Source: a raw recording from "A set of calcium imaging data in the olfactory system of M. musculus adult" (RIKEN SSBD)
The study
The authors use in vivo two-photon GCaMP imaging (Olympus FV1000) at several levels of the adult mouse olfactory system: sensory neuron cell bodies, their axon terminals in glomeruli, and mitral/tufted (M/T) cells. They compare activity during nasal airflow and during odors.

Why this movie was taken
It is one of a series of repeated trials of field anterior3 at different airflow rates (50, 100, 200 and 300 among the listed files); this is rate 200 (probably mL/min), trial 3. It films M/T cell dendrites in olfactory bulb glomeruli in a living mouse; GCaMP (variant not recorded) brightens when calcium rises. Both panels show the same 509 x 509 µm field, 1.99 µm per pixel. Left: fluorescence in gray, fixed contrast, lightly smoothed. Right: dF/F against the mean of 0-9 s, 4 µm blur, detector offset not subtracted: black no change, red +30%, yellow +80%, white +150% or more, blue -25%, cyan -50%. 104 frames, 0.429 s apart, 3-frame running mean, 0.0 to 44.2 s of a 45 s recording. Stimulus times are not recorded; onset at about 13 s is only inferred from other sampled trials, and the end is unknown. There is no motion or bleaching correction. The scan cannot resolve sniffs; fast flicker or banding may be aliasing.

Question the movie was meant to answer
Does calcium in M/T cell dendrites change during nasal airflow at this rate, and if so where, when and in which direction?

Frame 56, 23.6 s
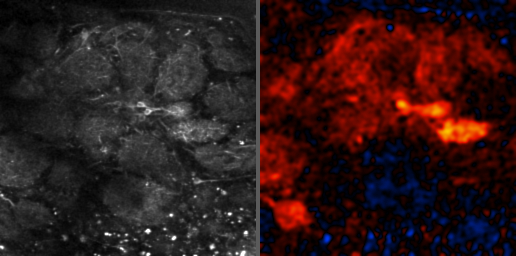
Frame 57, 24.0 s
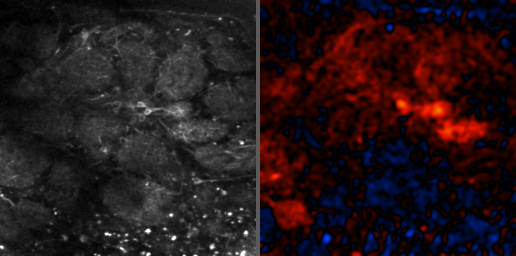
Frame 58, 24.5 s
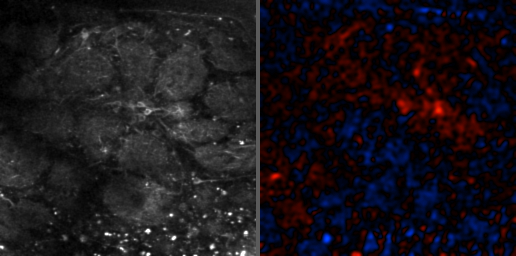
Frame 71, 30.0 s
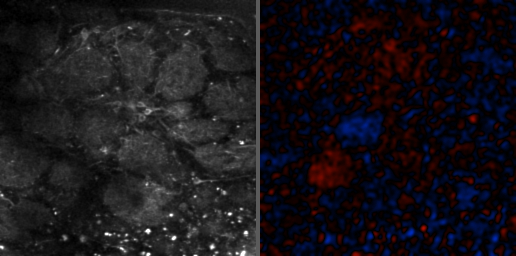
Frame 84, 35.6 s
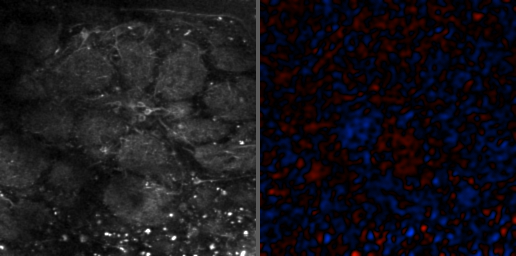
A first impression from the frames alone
One dim glomerulus gains calcium only after the main response has collapsed. Seen: its tuft rises to about 8-9% from 25.7 to 27.0 s, holds near 8% at 30.0 s, and fades unevenly by 35.6 s. The notes report the same timing in repeat trials, which argues against spontaneous bursting. Because detector offset is not subtracted, the true relative change in this dim tissue may be larger. Inference: rebound from inhibition, a delayed input such as slow odorant clearance, or an off-response to the loss of airflow.

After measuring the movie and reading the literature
One glomerulus lights up late, as others quieten
In a mouse's smell centre, one dim cluster of nerve-cell branches shows little detectable response of its own while air blows through the nose, but brightens for about ten seconds around or after the time the air is thought to stop, in all six recordings examined of one field of view.

What cannot be tested comes first: airflow duration never varies and no flow or breathing trace exists, so a response to the end of flow cannot be separated from a long delay after its start.

What is seen is solid. Most glomeruli in this field light up from about 13 s and, at rates 200 and 300, fall most steeply at about 24 s. One dim glomerulus rises late instead. In the main movie its mitral/tufted dendrites are at a minimum at 24.0 s, reach half their rise at 26.2 s, peak at 28.7 s near +21%, and are back to half by 35.2 s. The first reader's 8-9% understates this, though amplitude depends on the display black level. The change has the outline of a glomerulus, repeats in 6 of 6 movies at 16-21%, and has no counterpart in the baselines. Neither drift, clipping, averaging nor rendering accounts for it. It is not unique: a second glomerulus also rises late and matches it at rate 50.

During flow the tuft brightens, but less than the tissue around it. Six versions of the surround correction leave between -7.5 and +7.4%, and the late rise survives all of them at 12-20%. So any response of its own during flow is small; its sign is uncertain.

The single rate-50 movie separates two events. There the main response is down to a tenth by 17.2 s, yet the tuft stays flat until 22.7 s. Collapse of the neighbours' response is therefore not a sufficient trigger. The same movie also speaks against a strict OFF response: the rise begins about a second before the flow end inferred from the other rates. At rate 300 it begins about three seconds after. Onset is thus loosely, not sharply, associated with the presumed end of flow, and one trial each at 50 and 300 gives only a hint that stronger flow delays it.

The cause is untested. Rebound from inhibition lacks consistent support, because suppression at 300 disappears under another correction. A slow change in odorant, humidity or gas is at least as likely. A breathing change could contribute at 50, where the whole field rises by 7.5%.

OFF responses are known: the nearest paper opened, PMC3578271, found them in 2% of 91 responding glomerular regions, with offset locking shown in cells by varying odor duration. Sniff bursts can mimic them. What is left as new is one such case with airflow in mitral/tufted dendrites. The source paper was not readable. Varying flow duration, purified humidified air, and imaging axon terminals would decide.

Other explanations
Mechanisms overlap with timing, so the figures do not sum to 1.
1. Post-inhibitory rebound (~0.25). For: corrected trace -4 to -8% over 17-22 s at 300 with weights fitted at the onset peak, and onset is latest there. Against: with weights fitted on the decay it is about -1%; no suppression at 50 or 200. Inhibition that outlasts the main response, or does not lower calcium, is not excluded.
2. Delayed sensory input: odorant, humidity, gas or drying changing near the end of flow (~0.35). For: slow rise, ~10 s decay, glomerulus selectivity. Untested: no axon-terminal imaging of this field.
3. Delayed response to flow onset, or to recording time (~0.25, raised after). For: duration never varied; onset at 50 precedes the inferred flow end. Against: a 10-14 s delay is unusual, and onset varies from 22.7 to 27.5 s.
4. Breathing, sniff or arousal change (~0.15). For: whole field rises to +7.5% at 50; PMC3610170 links sniff bursts to apparent offset responses. Against: whole-field mean stays within about -3 to +1% late in 200_3 and 300_2.
5. Spontaneous burst (<0.02): 6/6 timing.
6. Motion, focus, bleaching, averaging or display (<0.03): checks.
7. Unmasking by falling neuropil (<0.03): signal rises above its own baseline.

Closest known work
PMC3578271 (opened), the nearest. Two-photon, mouse bulb. OFF responses in 3% of responding juxtaglomerular cells and 2% of 91 responding glomerular regions; varied stimulus length showed offset locking in cells; 4 of 7 inhibited cells rebounded. Same: rare glomerular increase after a stimulus. Differs: odor pulses, synthetic dyes and not M/T-specific GCaMP, no airflow-rate series. Left as new: an airflow rather than odor stimulus, in M/T dendrites, one glomerulus, without their duration test.
PMC3610170 (opened): M/T GCaMP2; odor offset can give apparent responses through sniff bursts. Differs: overall activity, breathing-driven, odor.
PMC8127944 (opened): M/T glomeruli; includes 1 s after a plume because of expected rebound. Does not show this case in the passages read.
PMC8059884 (opened): diverse slow and prolonged glutamate drive to M/T cells; suppression mostly inherited from input. No post-stimulus-only glomerulus in the passages read.
PMC8691435 (opened): honeybee glomeruli excited or inhibited by clean air. Insect; no OFF response in the passages read.
PMC3027679 (opened): rat, flow rate uncoupled from breathing, M/T units; deodorized airflow paces activity. No offset response in the passages read.
PMC4219419 (opened): M/T and interneuron dynamics; no OFF passage found.

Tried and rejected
- Motion, repeated frames, clipping, display rendering: excluded as the cause.
- Spontaneous bursting: excluded by 6/6 repeats.
- 'Triggered by collapse of the main response': not supported by the single 50 trial.
- Strict locking to flow end: not shown; onset 22.7 s at 50, 27.0-27.5 s at 300.
- Suppression during flow at 300: not robust to the neuropil weight. Small positive residuals at 200 (up to 7%) also shrink to 0-2% with decay-fitted weights.
- Uniqueness: rejected; a second glomerulus rises late, beats it at 50, and late maps outside the ROI correlate 0.36-0.72 between movies.
- Dating flow end at 50 from the lower-left glomerulus: failed, already at baseline by ~20 s.
- A check returned a plot but no numbers; rerun as a check.
- CO2-sensing (necklace) glomerulus: search only; abstracts place it caudally, the file says 'anterior'. Not tested.

